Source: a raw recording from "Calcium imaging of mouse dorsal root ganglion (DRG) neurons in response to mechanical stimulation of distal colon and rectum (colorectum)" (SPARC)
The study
The authors keep mouse colorectum, spinal nerves and DRGs connected ex vivo in warm Krebs solution, stimulate the colorectum mechanically and then chemically, and image sensory neurons in ganglia T12 to S1 to see which respond and where they lie.

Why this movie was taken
It is one of many recordings, not chosen for what it shows. It films the T12 ganglion of mouse 20200917 (saline group). The file name indicates graded colorectal distension (steps from 15 to 60 mmHg); onset times are not recorded. VGLUT2 sensory neurons express GCaMP6f (brighter when calcium rises); widefield. Only a small share of a ganglion's neurons serve the colon. Left: fluorescence as deposited, reduced in size. Right: the same field, aligned, showing each spot's rise over baseline relative to its surroundings (black none, white 7%), lightly smoothed in space and time. The right panel hides field-wide changes; focus shifts, movement or debris can light it up, and rings or crescents during shifts are probably dust. 175 frames, one in 7 of 1225, so brief events can be missed. No time stamps (complete recordings in this series last about 30 to 35 s); scale not recorded.

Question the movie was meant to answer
Do any neurons in this ganglion change their calcium signal during colorectal distension, and if so which, where and when?

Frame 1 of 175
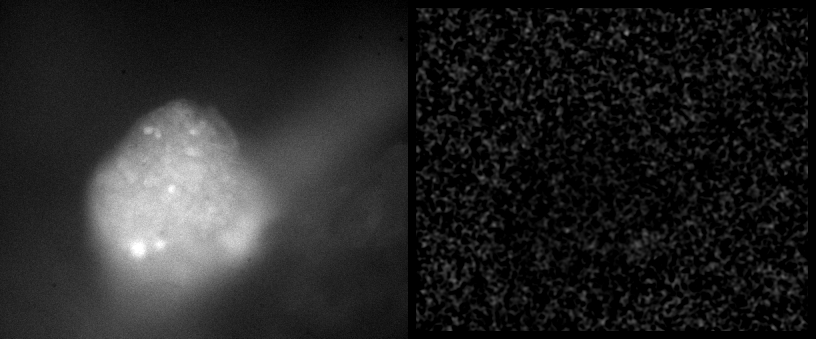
The T12 ganglion holds the cell bodies of sensory neurons whose single axon splits, one branch to the periphery and one to the spinal cord. It appears as a rounded mass with a dim, out-of-focus band leaving one side, probably its nerve or root. Colonic afferents reach thoracolumbar ganglia such as this mainly through the splanchnic nerves. When the gut wall stretches, mechanosensitive endings depolarise and fire; spikes that invade the soma open voltage-gated calcium channels, and GCaMP6f binds the entering calcium and brightens. Graded distension therefore asks which cell bodies receive colonic spikes, and whether they are low-threshold or recruited only near noxious pressures. Few are expected here, since most T12 neurons serve skin, muscle and other tissues.

At the start the ganglion looks quiet. Most somata merge into a diffuse glow, while a few stand out: a very bright one with a smaller neighbour near the margin away from the nerve, and several near the opposite, narrower end. Constant brightness could mean strong expression, high resting calcium or damage, so it is not evidence of firing. The rise-over-baseline map shows only speckle, with a barely raised, diffuse patch near the bright lobe on the nerve side, too weak and shapeless to call a neuron's response.

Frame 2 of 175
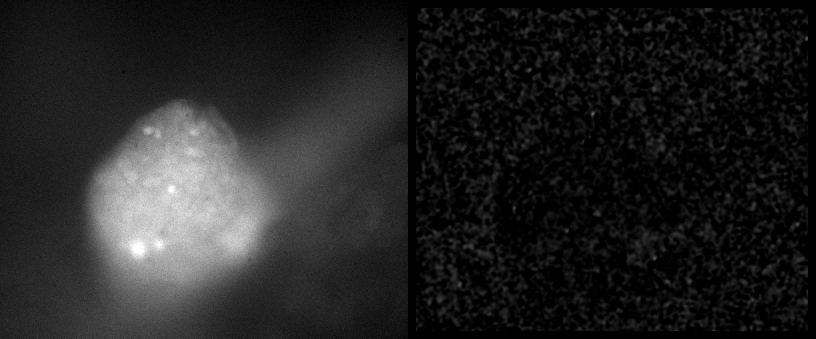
The T12 neurons remain at rest: no cell body raises its calcium between these two samples. The bright pair near the margin away from the nerve and the smaller bright cells at the narrow end keep their intensity and place, as expected if their brightness reflects expression or resting calcium rather than a burst of spikes. The rise-over-baseline map still shows only speckle; its few tiny points are smaller than a soma and lie on dark specks in the plain fluorescence, so they are dust rather than cells.

The faint patch beside the bright lobe on the nerve side persists, but it has neither grown nor taken on a cell's outline. Slight movement or a focus change at that lobe's edge would explain it as well as weak activity in deeper, blurred neurons. Either the distension has not begun or it has not yet recruited a visible T12 afferent; without onset times these cannot be separated.

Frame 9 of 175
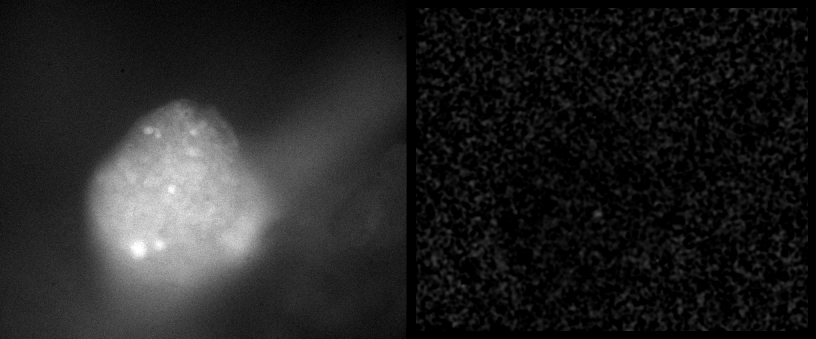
One neuron in the middle of the T12 ganglion may be starting to raise its calcium, though only slightly. A compact spot, about the size of the small cell bodies, stands out in the rise-over-baseline map, between the isolated bright central cell and the lobe on the nerve side. A trace was there earlier, and it is now clearer and has held its place over several consecutive samples, which random speckle would rarely do. A few spikes reaching the soma could open enough calcium channels to give so small a GCaMP6f rise. Spontaneous firing, a local focus change or an early response to colonic stretch remain possible; without onset times, I cannot assign it to distension.

The diffuse patch beside the nerve-side lobe has faded into the background without forming a cell, which favours slight movement or focus drift over neuronal activity. The constitutively bright cells still show no rise of their own, so any recruitment is limited to this one candidate.

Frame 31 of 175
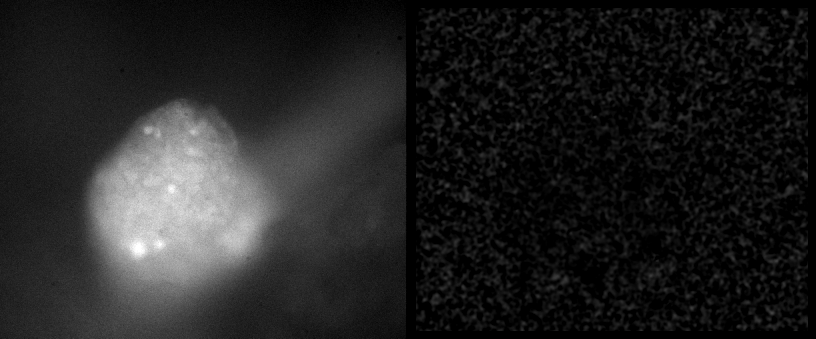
The candidate neuron in the middle of the T12 ganglion did not keep its calcium raised: its spot faded within the next four or so samples, leaving only faint flickers. If it was a real transient, it fits a few spikes followed by clearance of calcium from the soma, which GCaMP6f can follow in under a second or so. It does not fit an afferent firing steadily through a held stretch. The rise was only about one percent, so noise or a slight movement remains just as likely, and my earlier suggestion of a beginning rise is weakened.

Instead, a faint, rounded patch several small somata wide rose by one to two percent in the blurred margin beyond the bright pair, held for about two to three seconds and is now weak, with another beside the outer edge of the nerve-side lobe. The first patch stood alone, with no matching change along the ganglion's edges and no lasting displacement of the tissue, so a deep, out-of-focus neuron explains it at least as well as focus drift. Neither patch has a cell's outline. The constitutively bright cells stay steady, and no neuron is convincingly recruited yet.

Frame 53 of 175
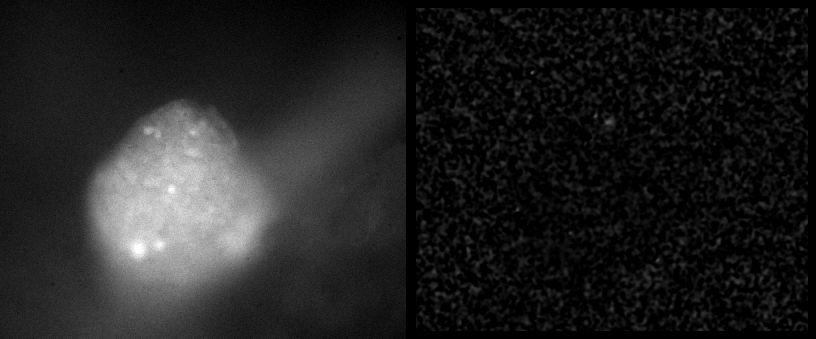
Two small neurons in the T12 ganglion have now shown calcium signals. First, a soma between the isolated central cell and the smaller of the bright pair brightened abruptly by about 3.4% and fell back with a time constant of roughly half a second. That shape fits one or a few spikes followed by clearance; in an earlier preparation of this kind, GCaMP6f resolved single action potentials (PMC6513768). The cell lies about one soma width from the first candidate, so it is a different neuron. It rose just as the whole ganglion shifted slightly, but no other spot lit up with it.

Then a neuron near the narrow end, just beside a constitutively bright cell on the nerve-facing side, raised its calcium over about a second and has held it about 3.5% above rest. A plateau needs continuing entry, so this cell is probably firing repeatedly. It began shortly after the ganglion moved back, and its bright neighbour stayed steady, so an edge shift is unlikely to mimic it. Tiny persistent points are dust. The shifts could mark the colon emptying and refilling and pulling on the nerve, but no pressure record confirms it.

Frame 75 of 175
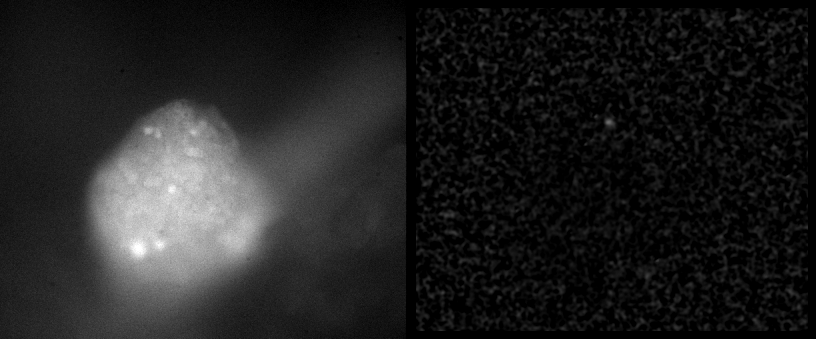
The neuron near the narrow end of the T12 ganglion has the most convincing calcium response so far, and it lasts for seconds. It stayed about 4% above rest for another second, climbed to about 9–10% within half a second, held there for about one second, and has since fallen to about 4%. At the usual recording length its calcium has now been raised for five to six seconds.

This course fits low-rate firing followed by a stronger burst, with calcium entering faster than pumps and buffers clear it. The jump came before the ganglion next shifted, and constitutively bright cells show no matching rise, so movement cannot account for it. The decline began at about the time of that shift. Other distension recordings in this series shift at nearly the same points, whereas a mucosal-flow recording hardly moves, so the shifts probably mark pressure steps starting or ending. A stretch-sensitive afferent excited during one step and released with it would give this time course, but spontaneous firing is not excluded. No second soma joins it. The faint patch at the nerve-side lobe's outer edge remains shapeless.

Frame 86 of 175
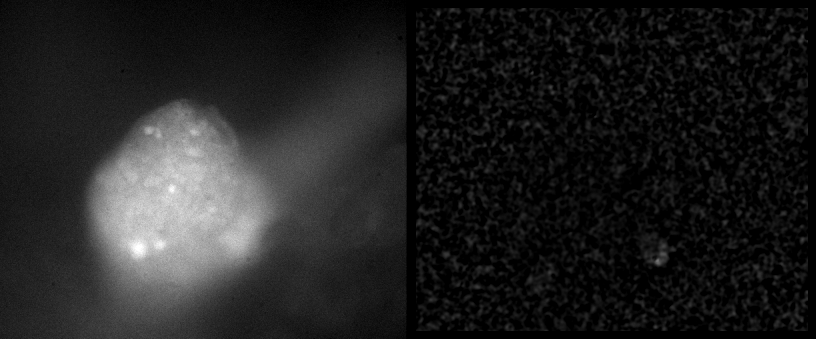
The narrow-end neuron is finishing its calcium response: its spot weakened gradually and sank into the speckle over about eight samples, roughly one and a half seconds at the usual recording length. The whole decline since its peak had a time constant of about two seconds, several times slower than the half-second fall of the small central cell's flicker. Slowing rather than abruptly stopping spikes would give such a tail, though a larger calcium load also takes longer to clear. There is no second rise.

The tissue at the outer edge of the nerve-side lobe then brightened progressively by about 2% over eight or nine samples, as a rounded patch wider than the small somata. A large or out-of-focus neuron, or several deep ones, could produce this. The sharp point on the patch is a fixed dust speck, but the broader rise remains when the speck is left out. A fainter patch has also reappeared beyond the bright pair. Because both lie where the ganglion's brightness falls off, movement or defocus is not excluded. No additional neuron is convincingly recruited.

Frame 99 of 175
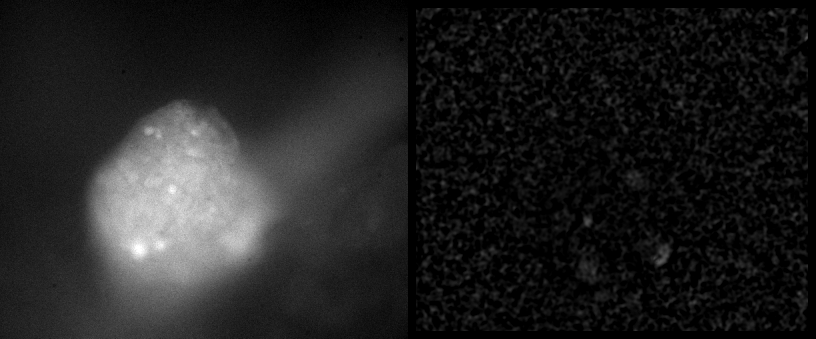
Several spots in the T12 ganglion are raising their calcium together, the first hint of grouped recruitment, though every rise is weak. A rounded patch appeared in the blurred tissue between the bright pair and the nerve-side lobe and grew over about two seconds at the usual recording length to about 1.5–2%. A fainter one near the nerve's exit became clear a little later. Both are wider than the small somata, as large or out-of-focus neurons would be. The rounded patch at the lobe's outer edge strengthened to about 3% on the same slow time scale, with a dust speck lying over part of it.

In the last two samples the small neuron between the isolated central cell and the smaller of the bright pair jumped by about 3.5%, the same cell and nearly the same size as its earlier flicker. It again rose just as the ganglion shifted. A pure movement artefact is unlikely, because no comparable spot appeared and the cell stayed dark during another, equally large shift. If these shifts mark the end of pressure steps, the cell may fire a few spikes when stretch is released; that is a guess. The narrow-end neuron stays quiet.

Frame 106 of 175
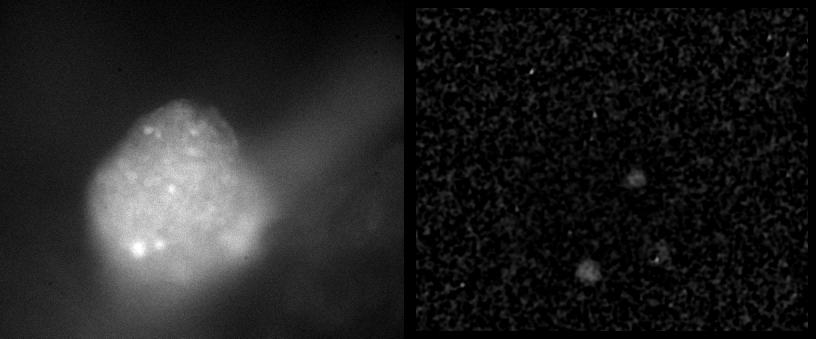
Two neurons in the T12 ganglion are now probably raising their calcium together. The wide patches between the bright pair and the nerve-side lobe, and near the nerve's exit, kept their places, paused briefly and then strengthened over about a second into rounded discs, reaching about 3.5% and 3%. A climb like this suggests sustained or quickening firing, with each spike's calcium adding to what pumps have not yet cleared. The narrow-end neuron stays quiet. The discs' breadth and soft edges fit large or out-of-focus somata.

Shared timing would suit two stretch-sensitive afferents recruited by rising colonic pressure, but the stimulus remains unconfirmed and a slow focus change is not excluded. The ganglion moved back only in the latest sample, bringing out tiny dust points, so that movement cannot explain the earlier climb.

The small central cell's signal has decayed with a time constant of about half a second, the same shape and size as its first flicker, as expected of a soma clearing calcium after one or a few spikes. The patch at the lobe is fading; the dark centre and point within it are the dust speck, not the whole signal.

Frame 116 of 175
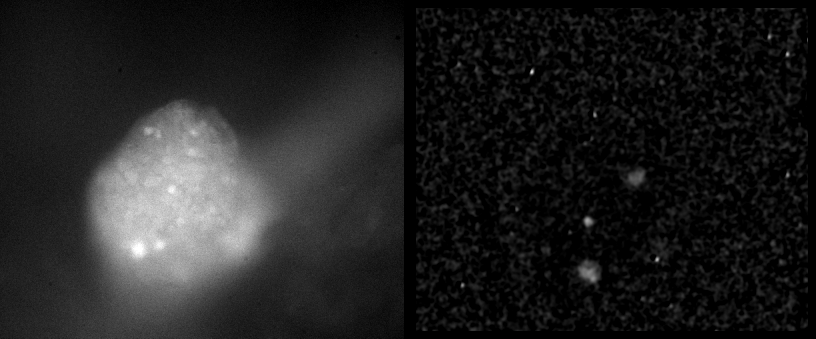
A small T12 neuron has probably started firing in earnest, joining the two wide candidates already active. The soma between the isolated central cell and the smaller of the bright pair, which had flickered twice before, was back at baseline and then rose to about 3.5% and on to nearly 8% within three samples, about half a second at the usual recording length. That is twice the size of its earlier flickers, so more spikes are probably adding their calcium before it is cleared. The ganglion was not shifting as the rise began, so movement does not explain it.

The two wide discs have kept their calcium raised for about two more seconds, the one near the bright pair strengthening slightly. That plateau suggests continued firing, as slowly adapting stretch-sensitive afferents could produce, although persistent defocus could also hold them up. The small cell's rise began about one and a half seconds after the ganglion's last shift. If that shift marks a new pressure step, the delay might reflect a high threshold or slow build-up of wall stretch, but no pressure record confirms it. The patch at the lobe's outer edge is fading around its dust speck.

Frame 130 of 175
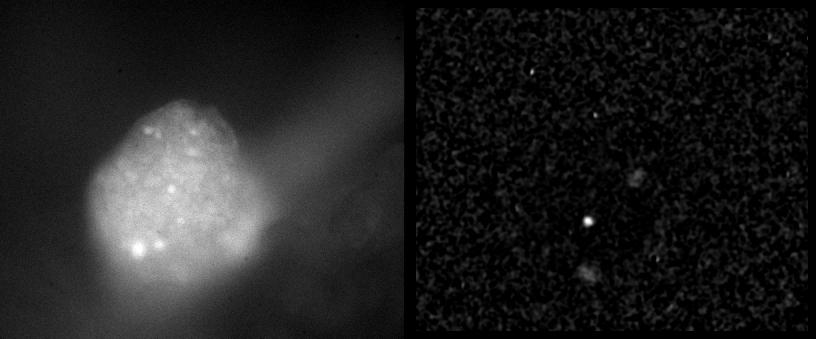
The small neuron between the isolated central cell and the smaller of the bright pair is now the ganglion's clearest responder. After a slight dip its calcium climbed to about 16% above its surroundings within roughly 1.3 seconds at the usual recording length, beyond the map's 7% ceiling. It then sagged to about half that and began to recover, and its soma now also stands out in the plain fluorescence. This uneven course fits repeated spike bursts, each adding calcium before pumps have cleared the last, rather than one burst followed by simple decay.

The two wide discs held their level while the small cell climbed and only then began to fade together, so a shared focus change is unlikely to explain the small cell's rise. Their gradual fall could be two afferents adapting or slowing their firing as calcium is cleared, but parallel fading also fits slow defocus, so they remain less certain. The small neuron could be a higher-threshold colonic afferent driven by stretch, though without a pressure record its firing could be spontaneous.

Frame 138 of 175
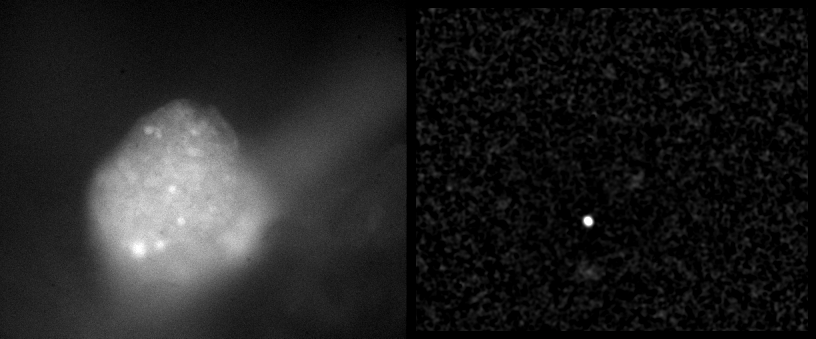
The small neuron between the isolated central cell and the smaller of the bright pair is still loading calcium, so it is probably firing at a sustained or rising rate. Over about 1.5 seconds at the usual recording length its signal rose, with small swings, from about 13% to between 15 and 19% above its surroundings, and its soma is also more distinct in the plain fluorescence. The widening of its saturated centre means the rise exceeds the map's scale, not that the cell swells. GCaMP6f would have begun to dim had spikes stopped, so calcium is entering at least as fast as pumps remove it. A slowly adapting afferent under continued or increasing stretch could do this; spontaneous firing, after-discharge or release from internal stores could too.

The two wide discs dropped to under half or about half of their peak and then levelled off near 2%, while the small neuron climbed. The signals are therefore separate, but this still does not distinguish adapting afferents from slow defocus. The narrow-end neuron stays quiet, and no new soma joins.

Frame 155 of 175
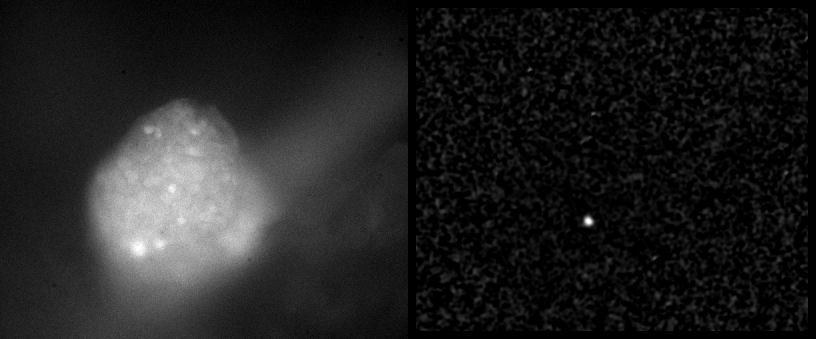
The small neuron between the isolated central cell and the smaller of the bright pair has probably slowed or paused its firing after a sustained discharge. Its calcium peaked about 20% above its surroundings and stayed near 17–20% for about two seconds at the usual recording length, so spikes must have kept replacing what pumps removed. It then lost about two thirds of that rise over roughly one second, and the soma dimmed in the plain fluorescence. That fall fits reduced calcium entry, with pumps and buffers clearing the soma and GCaMP6f following. A sharp rebound to about 11% in the last two samples shows another burst rather than silence.

The ganglion shifted again early in this period and then settled slowly. The wide discs lingered near 1.5–2%, with faint patches beside them around the shift, and had almost sunk into the speckle by the end. They had been declining for several seconds before the small cell fell, so one common cause, such as falling pressure, is not required. The constitutively bright cells look steady, so focus alone does not explain the small cell's swings. The narrow-end neuron stays quiet.

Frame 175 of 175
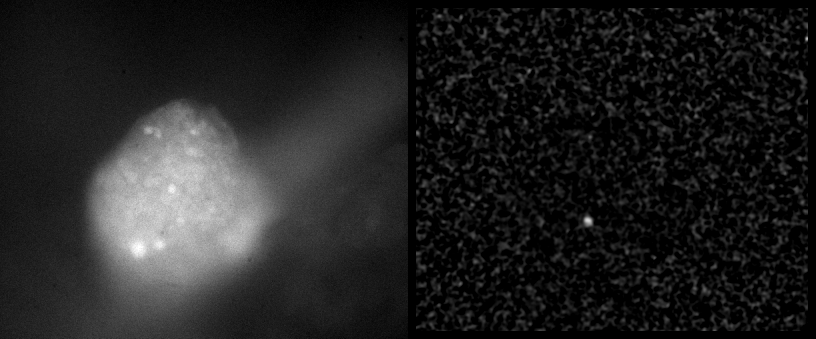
The small neuron between the isolated central cell and the smaller of the bright pair has shifted from a sustained discharge to probable intermittent bursting with a slow, fairly regular beat. Over about four seconds at the usual recording length its calcium fell to about 5%, rebounded to nearly 14%, dropped and recovered to about 10.5%, sank to about 2.4%, then rose again to at least 7.6% as recording ended. The peaks lie six to eight samples apart, a little over a second. Each rise takes one to three samples and needs new calcium entry; each fall takes about a second, as expected of clearance during a lull. The declining peaks would fit an adapting afferent or weakening drive. Small focus or movement pulses are an unlikely cause, because the constitutively bright neighbours stay steady and the tissue only drifts slowly.

No other soma joins; the narrow-end neuron is quiet and both wide discs have gone. The recording thus supports one clear responder, one convincing response of about seven seconds at the narrow end, and two less certain discs. Without pressure times, none can be firmly assigned to colonic distension.

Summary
A T12 sensory neuron conducts spikes from its peripheral ending. When spikes invade the soma, calcium enters, GCaMP6f brightens, and pumps then restore baseline. Times below assume the usual 30–35 s recording.

The ganglion was nearly quiet until about 6–7 s, when a small neuron between the isolated central cell and the smaller of the bright pair flickered by about 3.4% (frames 34–37). A narrow-end neuron then responded for about seven seconds: it rose from frame 44, held near 4%, peaked at 9–10% (frames 62–66, about 11–13 s) and was back by about frame 84. Three wide patches followed. One at the nerve-side lobe's outer edge was strongest around frames 93–99. Two discs began around frames 89–95, plateaued at frames 106–123 and were gone by about frame 160.

The small central neuron flickered again at frames 98–99, rose strongly from frame 114 (about 20–23 s), reached about 20% at frames 140–143, fell by frame 153, then rebounded repeatedly until the end. This fits sustained, then intermittent firing. The constitutively bright cells stayed steady.

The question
Partly. Two neurons clearly changed their calcium: the small central one (frames 34–37, 98–102, then 114 to the end) and the narrow-end one (frames 44–84). The two wide discs, near the nerve's exit and between the bright pair and nerve-side lobe, are probable but less certain (frames 89–155). The lobe's patch is uncertain: a dust speck causes its point and dark centre, but not the broader rise of about 3%.

There is indirect timing. The ganglion shifted slightly near frames 33, 40, 65, 73, 98 and 106. Two other distension recordings shift near all of these frames and another near some, an older one at different frames, and a mucosal-flow recording hardly moves. These intervals would suit 25-sample pressure steps with short gaps, like the 5 s steps of 15, 30, 45 and 60 mmHg used in an earlier preparation of this kind (PMC6513768). If so, the narrow-end neuron fired during the second step and declined as it ended, the small neuron flickered when the first and third ended, and its main discharge began in the fourth and outlasted it. This remains an inference: there is no pressure record, no repeat in this movie, and the narrow-end cell's silence at later, higher steps is not what simple threshold coding predicts.

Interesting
1. The small neuron progressed from two nearly equal flickers to a sustained rise, then rebounds a little over a second apart. The flickers may be one or a few spikes at stretch release; the later rebounds could reflect after-discharge, intrinsic bursting or colonic contractions. The earlier preparation's bath contained nifedipine (PMC6513768), which relaxes gut muscle; if it was used here, contractions are less likely. The fluctuations are certain, their cause is not. Full-rate traces aligned with pressure, then blocking nerve conduction, would separate these.

2. The two wide discs rose and faded nearly together. They could share a stimulus or be coupled: colitis raised neuron–neuron coupling in mouse DRG to about 12%, against 0.7% in controls (PMC4602093), so coupling is unlikely in this saline animal. Defocus still fits. A second recording of the same ganglion, apparently at another focal plane, shows a soma-like spot near the disc by the bright pair, which favours a blurred neuron there. Confocal imaging, repeated distension and a gap-junction blocker would test this.

3. The brightest cells never visibly responded. The brightest one is partly saturated, so a rise there could be hidden; its smaller neighbour, the isolated central cell and the bright narrow-end cells are essentially unsaturated and varied by only about 1%. They may simply serve other tissues, or carry high resting calcium, strong expression or damage. High potassium, ratiometric calcium imaging and a dead-cell dye would distinguish these.

